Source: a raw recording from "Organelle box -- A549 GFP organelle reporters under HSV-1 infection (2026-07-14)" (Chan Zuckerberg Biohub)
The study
Live A549 human lung adenocarcinoma cells, each well carrying one GFP-tagged organelle marker, are left uninfected or infected with mCherry-tagged herpes simplex virus 1 at MOI 3 and imaged every 3 h on a spinning-disk confocal. The collection allows organelle reporters to be compared with and without infection.

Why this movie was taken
It is one of 18 uninfected control fields for this marker (wells A3, B3); 32 infected fields were also filmed. Top left: GFP, labelled ATG101 (autophagosome formation sites) by the archive; the name is doubtful, and the line may have been swapped with EDC4 (P-bodies). Top right: label-free phase, one plane. Bottom left: the viral mCherry channel, one plane; no virus was added here. Bottom right: Hoechst (DNA), one plane. GFP is a maximum projection that may not span the cells' whole depth. Seven frames, at 0, 3, 6, 9, 12, 15 and 18 h after virus was added to the infected wells; 0.351 µm per pixel. Fluorescence has gamma 0.7 and fixed contrast; the brightest parts can saturate. Bleaching, drift and focus are uncorrected. Cells can move, divide or detach unseen between frames.

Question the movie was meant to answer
Without virus, how do the GFP reporter's distribution, the cells and their nuclei look over 18 h, and does anything change?

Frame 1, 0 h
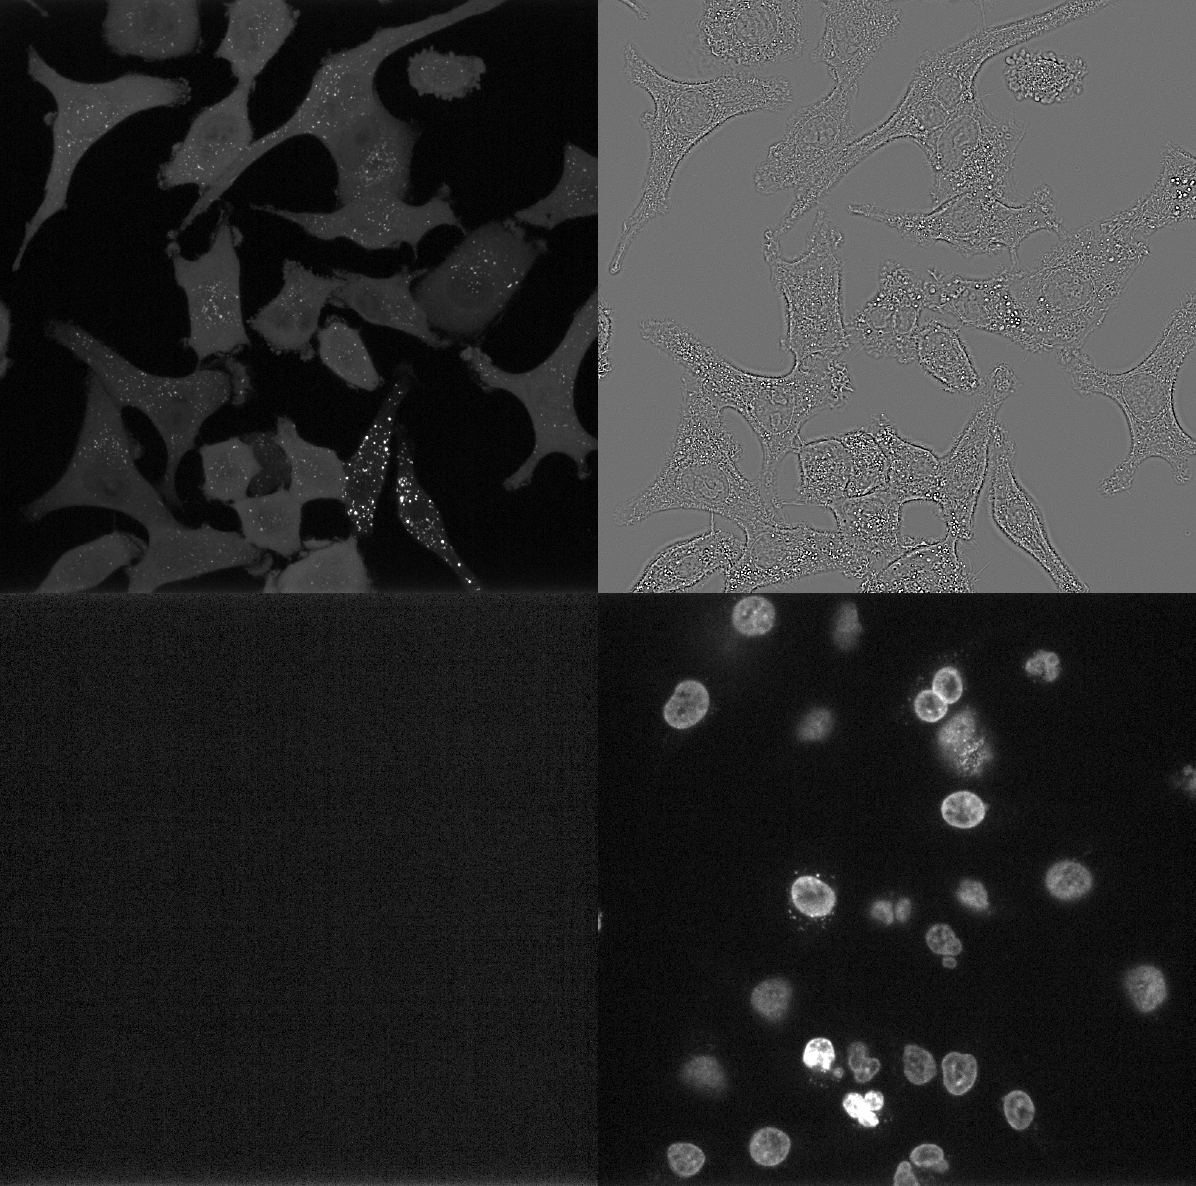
These are A549 lung carcinoma cells growing sparsely without virus, the baseline against which HSV-1-driven changes in the organelle reporter will be judged. If the reporter is ATG101, it belongs to the ULK1 complex, which is known to be largely cytosolic and to gather at autophagosome formation sites, especially on starvation. If it is EDC4, it scaffolds P-bodies, the mRNA-decapping condensates that many growing cells carry constitutively. Both can give a diffuse pool plus puncta, so this frame cannot settle the name.

Most cells are attached and spread, many with long protrusions, and hold a diffuse cytoplasmic pool with small scattered puncta. Two neighbouring spindle-shaped cells differ sharply: their reporter is concentrated in large, bright puncta over a dim cytoplasm, perhaps through different expression, a distinct subclone or a stress state.

The nuclei are also mixed. Many are smooth ovals, but several are lobed or fragmented, some with small satellite bodies that are probably micronuclei. Two in the lower cluster are intensely Hoechst-bright and clumped, suggesting chromatin condensation and early death, although their cells remain attached with mostly diffuse GFP. So the control already contains abnormal cells at time zero. The mCherry channel shows no signal above background, as expected without virus.

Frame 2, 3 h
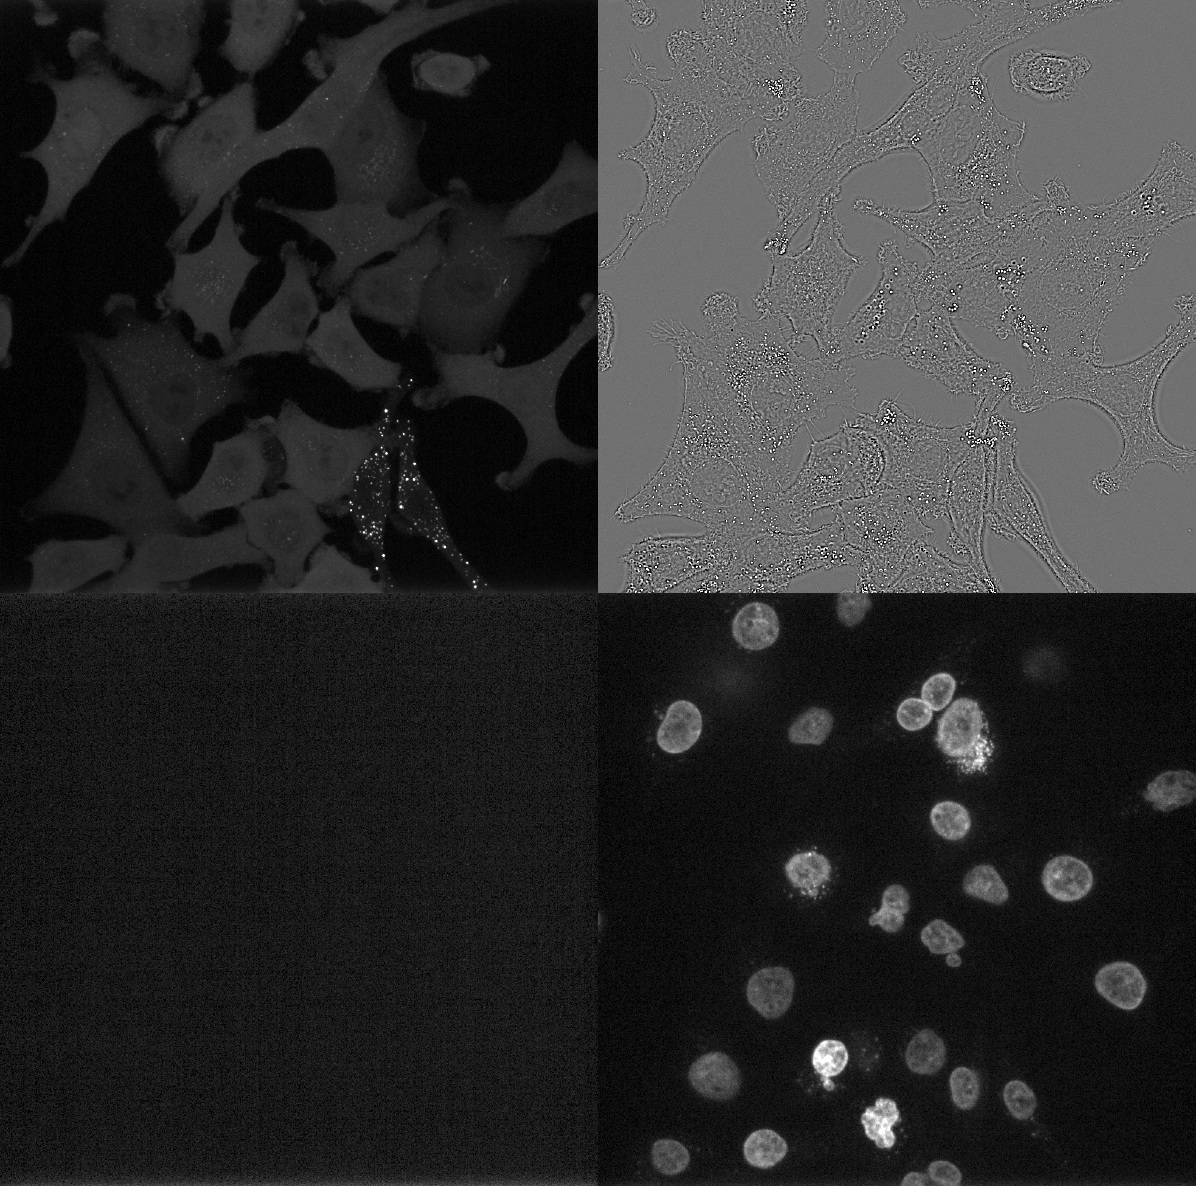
The cells are spreading and moving into contact, while most of them lose visible reporter foci. Cell cover rises from about 47 to 57% of the field. Outside the two strongly punctate cells, detectable foci fall from about 32 to 5 per 1,000 µm² of cell. This could be recovery from handling stress, with fewer autophagosome formation sites or smaller P-bodies. The diffuse signal also dims by about a quarter, so it does not visibly gain what the foci lose; flattening or bleaching may contribute. Lost focus alone is unlikely, because the two strongly punctate cells keep large, sharp foci, and other uninfected fields show the same fall.

Many nuclei look broader and sharper, consistent with flattening but also with a better focal plane. Hoechst-positive granules have become more prominent beside some nuclei, probably dye in lysosomes. The two intensely stained nuclei remain but look less compact, and their cells stay attached, weakening my earlier suggestion of early death. Beside them, a reporter-poor cell wedged between two neighbours, about a third as bright as they were at 0 h, has narrowed to a sliver and its lobed nucleus is barely visible; it may be dying or leaving the focal plane. The isolated upper-right cell has lost its blebbed outline and stands rounded, its nucleus out of focus. No viral signal appears.

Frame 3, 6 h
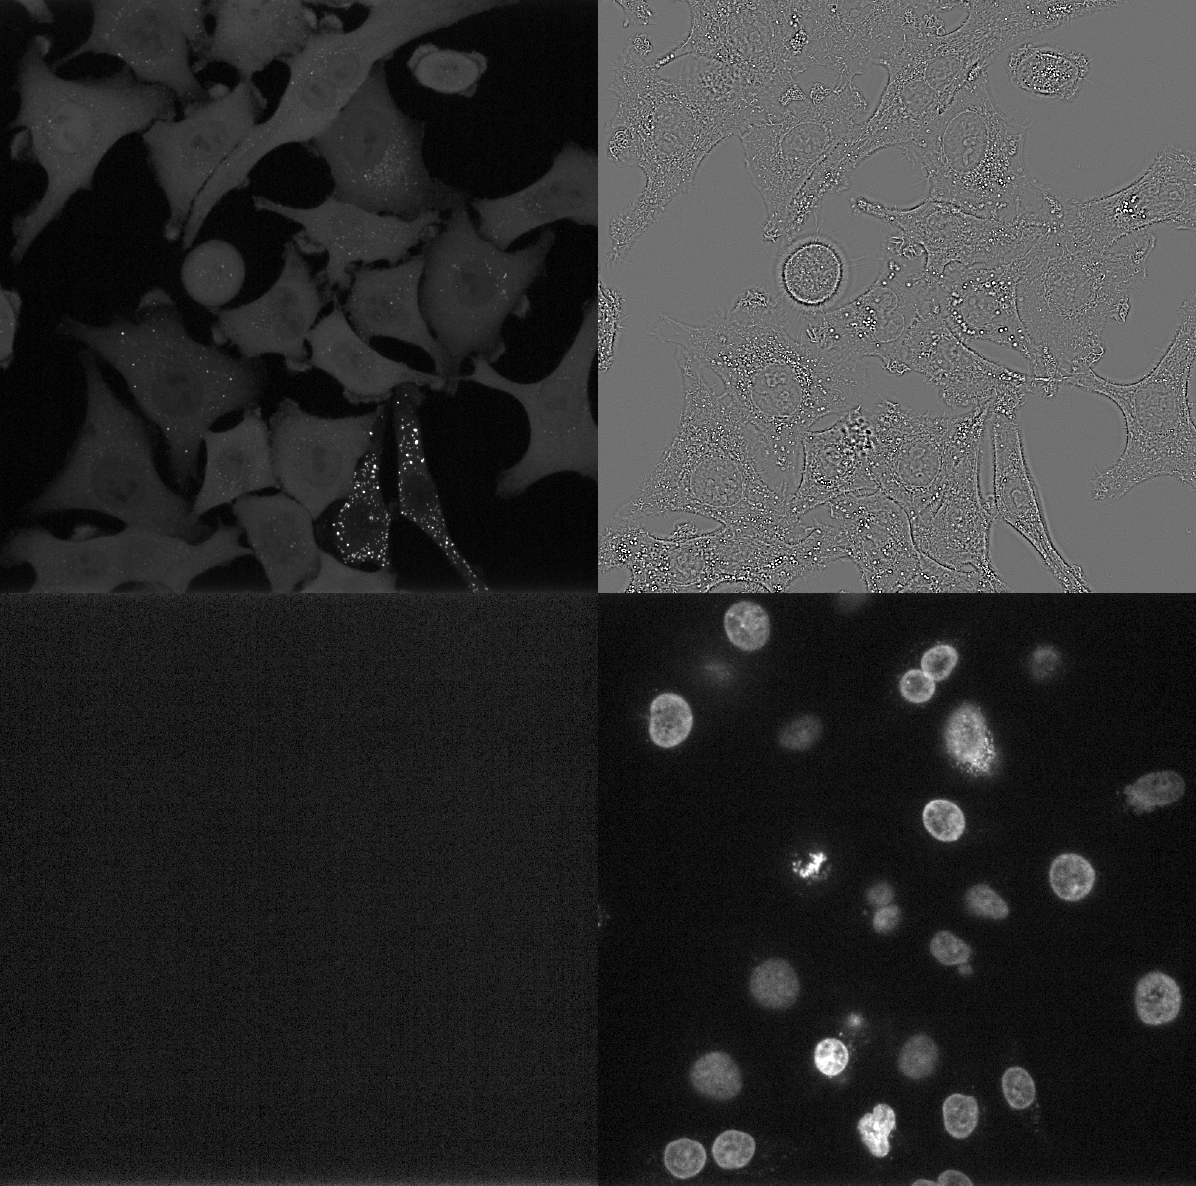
One cell has entered mitosis, showing that the uninfected culture is still cycling. At 3 h it was spread, with an interphase nucleus ringed by Hoechst-positive granules. It is now a smooth sphere whose DNA is condensed into a bright, irregular bar, consistent with prometaphase or metaphase. The specks around the bar may be unaligned chromosomes, but could be the earlier granules, probably dye-loaded lysosomes. Its reporter is mostly diffuse, yet a handful of small foci remain, fewer than the dim cluster around its nucleus at 3 h. P-bodies are known to disassemble in mitosis (PMC3534667), and autophagosome formation is repressed then (PMC7138195), so these remaining foci do not settle the marker's identity.

Several interphase cells, notably the large one at lower left, show clear puncta, but across the field foci stay at about a fifth of their 0 h density while the diffuse signal has nearly recovered. The loss of foci has therefore persisted, and bleaching does not explain it. The two strongly punctate cells keep their large foci; the left one has broadened, with foci surrounding a dark nucleus.

The reporter-poor cell in the lower cluster has gone. A mass of coarse, phase-dense vesicles and a small blurred Hoechst body lie in its place, so it has probably died. Both Hoechst-bright nuclei beside it persist in attached cells, further weakening the early-death reading for them. There is still no viral signal.

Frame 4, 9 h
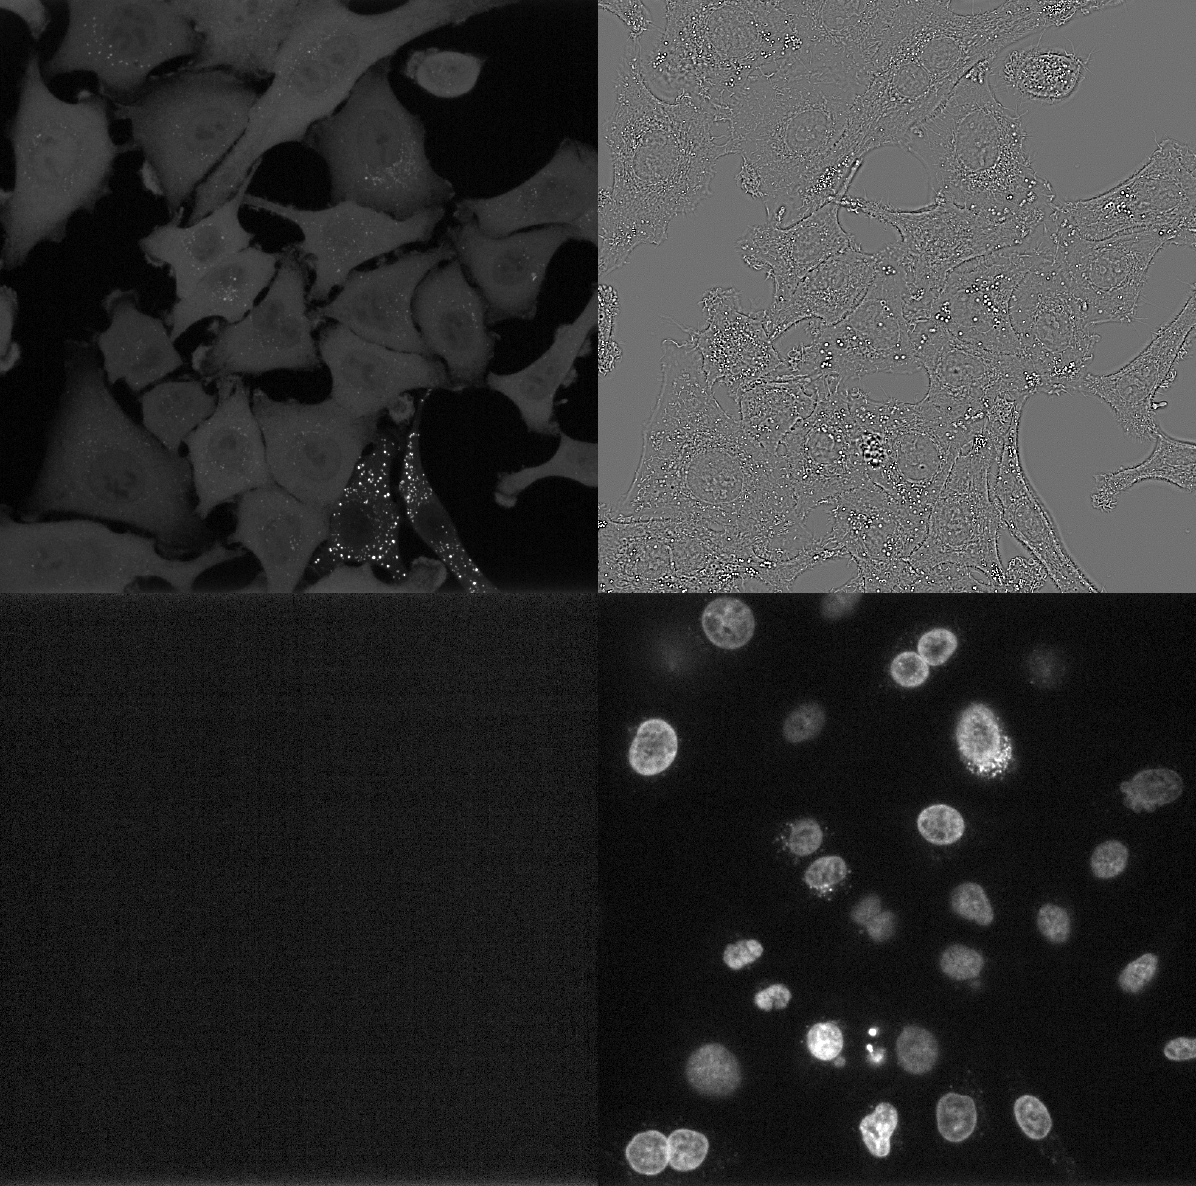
The uninfected culture is proliferating: the rounded mitotic cell has completed division, and three other cells appear to have divided unseen between frames. The mitotic cell has been replaced by two spread neighbours with interphase nuclei, each bordered by Hoechst-positive granules. This favours the earlier specks being dye-loaded lysosomes passed to both daughters, rather than unaligned chromosomes. The large punctate cell at lower left and two cells at the right have likewise given way to smaller pairs. The lower-left pair's compact, indented nuclei suggest recent mitotic exit.

Both daughters of the first pair hold foci, with a bright cluster in one, but the lower-left pair has far fewer than its mother, about 7 between them against 25. Foci thus become sparser around this division and may re-form afterward, which either marker could do. The two strongly punctate cells keep their foci.

Very bright, compact Hoechst bodies now lie in the vesicle-rich cluster between two intact nuclei, where the reporter-poor cell was lost by 6 h. They are probably its apoptotic remnants, perhaps engulfed by a neighbour. Viral signal remains absent.

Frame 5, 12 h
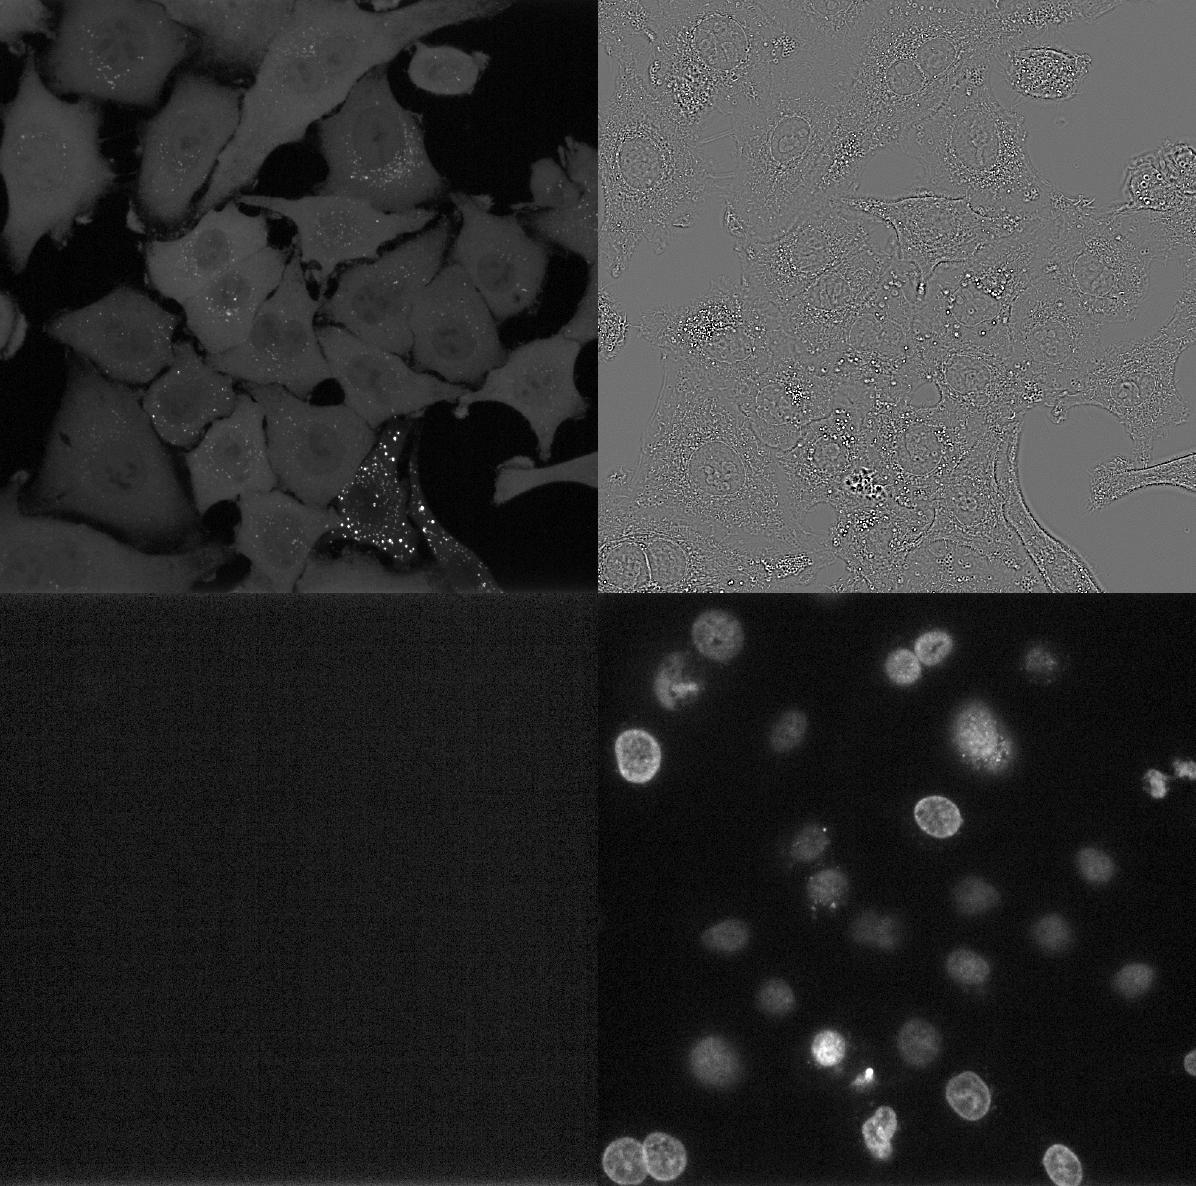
The culture is still cycling, and the pair born at lower left before 9 h is settling into interphase. Their compact, indented nuclei have become rounder and smoother, the cells have spread, and reporter foci have risen from about 7 to 31 across the two, supporting my guess that foci re-form after mitosis. At the right edge, a cell with one irregular nucleus at 9 h is replaced by rounded, blebbing cell bodies with two small, clumped DNA masses and mostly diffuse reporter. This is probably a division near its end, though apoptotic fragmentation is possible.

Puncta are clearer in many cells, rising from about 7 to 12 per 1,000 µm² even as many nuclei blur. Other uninfected fields show a similar rise at this time, so a shared focal shift is as likely as a biological change, and it may also inflate the lower-left recovery. In one upper-central cell the puncta still crowd beside the nucleus, where Hoechst-positive granules also lie. That hints at a lysosomal or autophagic region, but autofluorescence could contribute and P-bodies are not excluded.

The left strongly punctate cell keeps its large foci; its neighbour has moved partly out of view. The apoptotic-looking bodies have drawn into a tighter cluster, consistent with clearance. Among the upper-left cells, a crescent-shaped nucleus curves around a bright DNA bar in a vesicle-filled area that showed only a blur before; it may be a dying or engulfed cell. No viral signal appears.

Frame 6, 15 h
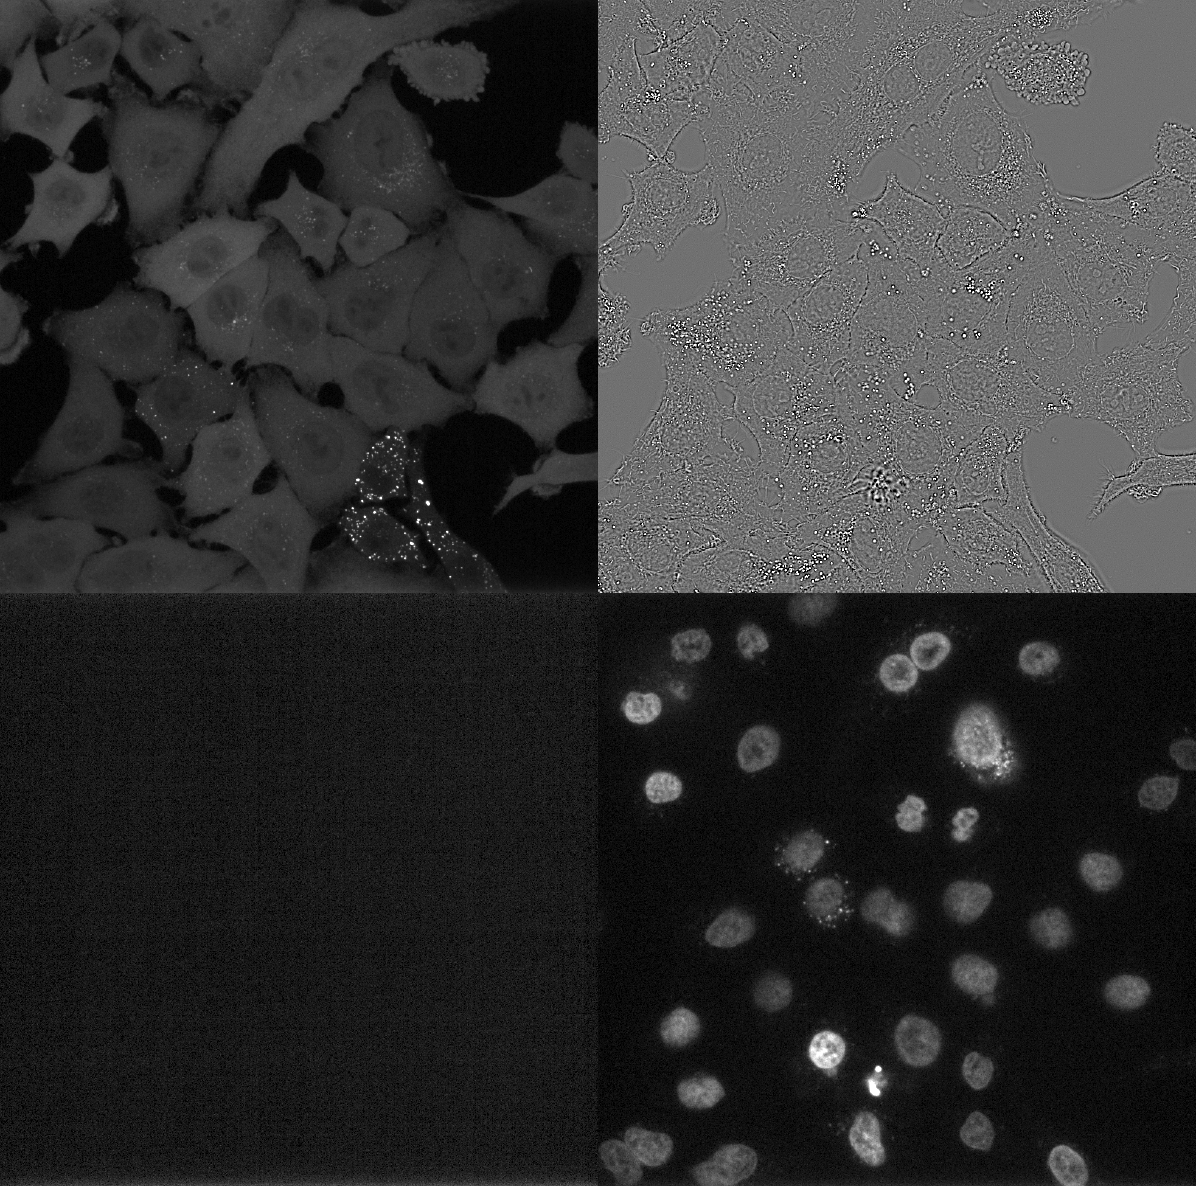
The culture goes through a burst of division: five cells that each had one nucleus at 12 h are now pairs of smaller daughters, at upper left, left, centre, lower left and in the strongly punctate cell. The central pair's compact, lobed nuclei suggest recent mitotic exit. At the right edge, the clumped DNA has given way to interphase nuclei in spread cells, so that event was very probably division, not apoptosis.

Both daughters of the punctate cell carry many bright foci over a dim cytoplasm. The state is therefore passed on through division, favouring a stable expression difference or subclone over transient stress. Its foci either survived mitosis or re-formed within 3 h, whereas the left and lower-left daughters show few.

The isolated upper-right cell is blebbing again, but its nucleus is intact, so death is not established. The apoptotic-looking remnants persist, so clearance is incomplete. The crescent nucleus at upper left has been replaced by faint Hoechst fragments, which fits a second death but could also be a body leaving focus. No viral signal appears.

